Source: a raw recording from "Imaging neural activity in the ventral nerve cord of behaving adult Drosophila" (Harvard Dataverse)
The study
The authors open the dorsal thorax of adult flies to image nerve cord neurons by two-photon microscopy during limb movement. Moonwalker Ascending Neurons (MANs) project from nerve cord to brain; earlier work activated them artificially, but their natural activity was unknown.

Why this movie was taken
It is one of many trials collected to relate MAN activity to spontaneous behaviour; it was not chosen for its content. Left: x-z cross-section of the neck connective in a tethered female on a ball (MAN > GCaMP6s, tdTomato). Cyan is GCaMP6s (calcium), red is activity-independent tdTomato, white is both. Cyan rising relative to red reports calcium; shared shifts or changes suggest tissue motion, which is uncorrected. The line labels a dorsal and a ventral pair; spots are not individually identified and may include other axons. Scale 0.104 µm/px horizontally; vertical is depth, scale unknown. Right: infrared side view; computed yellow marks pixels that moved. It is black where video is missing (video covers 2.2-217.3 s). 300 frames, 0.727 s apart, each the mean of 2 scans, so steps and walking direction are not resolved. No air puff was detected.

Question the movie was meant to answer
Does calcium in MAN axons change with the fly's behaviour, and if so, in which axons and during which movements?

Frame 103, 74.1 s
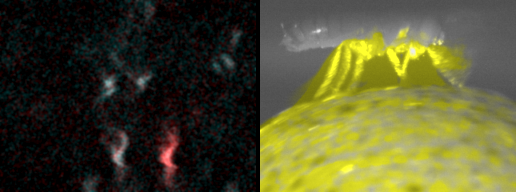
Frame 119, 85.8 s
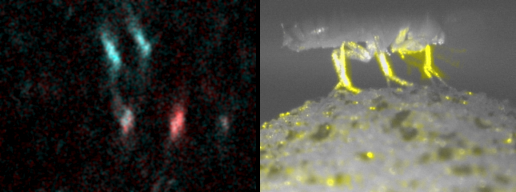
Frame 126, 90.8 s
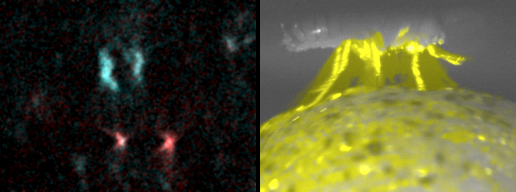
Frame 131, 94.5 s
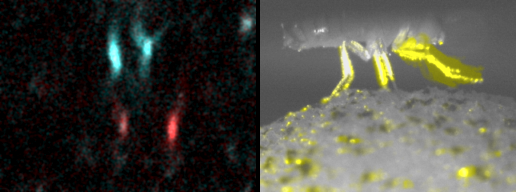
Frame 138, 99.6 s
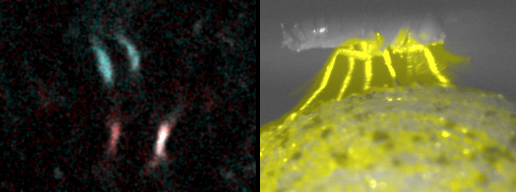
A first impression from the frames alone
Similar-looking walking accompanies nearly empty and then strongly filled upper axons a few seconds apart. Seen: through 76-84.3 s the legs swept wide, the ball turned fast and both upper axons were tdTomato-dominated. After the surge from 85.1 s, wide sweeps and ball rotation returned by 86.5 s, yet GCaMP was still strong at 90.8 s. Inference: several seconds is longer than the roughly 3 s decay seen in stance, so firing was renewed. The axons may report a variable the side view barely shows (push force, walking direction, load, turning) or a persistent internal state set by the halt.

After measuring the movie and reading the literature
Axon calcium follows stride interruptions, not walking itself
In a walking fly, a pair of nerve-cord axons was almost calcium-free during one unbroken run and bright during another a few seconds later, and the second run differed in being broken up by brief slow-downs, after which the calcium signal tends to rise in all four flies examined.

What cannot be tested comes first: the movie gives one leg snapshot per 0.73 s and no sign of ball rotation, so pushing cannot be told from slowing, and the two bouts cannot be fully matched.

Moonwalker ascending neurons run from the nerve cord to the brain. The first reader saw one stretch of walking with almost no calcium in the upper axon pair and another, seconds later, with a strong signal. The contrast is real. GCaMP mostly sat at 0.04-0.15 between 75.6 and 84.3 s and at 0.43-0.71 from 86.5 to 90.9 s, with tdTomato nearly steady. It survives choosing pixels from tdTomato alone, and the lower pair does not change, so motion, focus, two-scan averaging or display scaling is an unlikely source.

The bouts differ in behaviour. In the first the legs swept fully until 83.6 s. The second was broken near 85.1-85.8 s and again at 88.0-88.7 s. Two-scan averaging and single snapshots hide such breaks.

Calcium falls with a half-life near 2.3 s in the one decay wholly within walking and in the clearest mostly still ones. A single surge at 85.8 s would leave about 0.14 by 90.9 s; 0.66 was seen. Renewed activity is therefore a sound inference, barring indicator saturation, and the peaks of estimated input lie beside the two breaks.

Does this generalise? In four of four flies a full-to-partial sweep transition was followed by more input than continued full sweeping (p<=0.018). Counting events, 116 of 169 breaks were followed by a rise, against 33 of 144 uninterrupted windows. Several results go the other way. About a third of breaks had no rise. The same-frame comparison is null in two flies, and the one-frame lag was chosen after seeing the data. Time since a break predicts the signal in only two flies. Large single-frame rises in the main movie were not enriched near breaks in an early, broad test. Coming to rest did not raise input, whereas starting from rest did, so the cells do not simply report halting. A small residual input at 89.4-90.9 s leaves a persistent state possible. Turning is less likely: within full or partial sweeps, yaw-like blur did not predict input.

Most of this is expected. The source paper ties dorsal MAN events to six-leg pushdown, and a later survey finds pushing strongly and forward walking weakly represented, noting that the two often co-occur. What remains as new is modest: the contrast between similar-looking bouts and its association with breaks in the sweep. Cause, and whether the breaks are pushdowns, is untested.

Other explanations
1. Six-leg pushdown as published, with partial sweeps merely its marker (about 0.5; a version of the best account, and the most conservative reading). Not separable here.
2. Persistent internal state after the halt (about 0.12). For: residual input at frames 124-126 and high signal for 5 s. Against: a second break at 122-123 accompanies refilling. Not excluded by one bout.
3. Turning (about 0.08). For: yaw-like blur at 118-119 and 122-123; weak whole-movie rho 0.12-0.15. Against: no yaw relation within full sweeps (rho -0.12, p=0.25, n=102) or partial sweeps (rho -0.02, p=0.84, n=94), and the partial/full difference remains in low-yaw frames (0.53 sd, p=0.004). The axis estimate is noisy, and left/right or forward/backward is untested.
4. Indicator lag from the 85 s event alone (<0.05): predicted 0.14, seen 0.66; saturation could slow early decay.
5. Motion, focus, pixel selection or display (<0.02): see observation details.

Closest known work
PMC6197219 (opened): same neurons and data; dMAN events at six-leg pushdown. It does not compare walking bouts. PMC10076225 (opened, passages): nearest for the dissociation; MANs show prominent encoding of pushing and backward walking and weaker encoding of forward walking, which 'often co-occurs with pushing'. It gives mean activity per behaviour. What is left as new is small: the seconds-scale contrast between similar-looking bouts and its link to breaks in leg sweep. PMC11446846 (opened, passages): Brake ascending neurons halt walking on activation; different cells. PMC12222017 (abstract only): connectome, not examined for MAN physiology.

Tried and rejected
Same-frame correlation of ratio with leg or ball tint: near zero (rho -0.08 to -0.14). Time since last break as a general rule: main -0.76, fly3 -0.57, fly1 -0.03, fly2 +0.22. Large single-frame rises near interruptions: 16/22, 12/14, 15/17, 8/10 against base rates 0.72, 0.68, 0.86, 0.56, so no enrichment in main; an early, broad test with mis-set leg rows in fly1 and fly3, corrected in a check. Same-frame partial-vs-full input: null in fly2 (p=0.68) and fly3 (p=0.33). Halting as such: walk-to-rest input not raised. Resumption of full sweep: raised in main and fly3, not significant in fly1 (p=0.06) and fly2 (p=0.28). Long uninterrupted sweeping is not always dark: ratio-corrected G above 60% of its 95th percentile in 1/38 (main), 3/38 (fly1), 3/16 (fly3), no frames in fly2. My earlier statement that signal rises at straight halts was untested and is withdrawn.

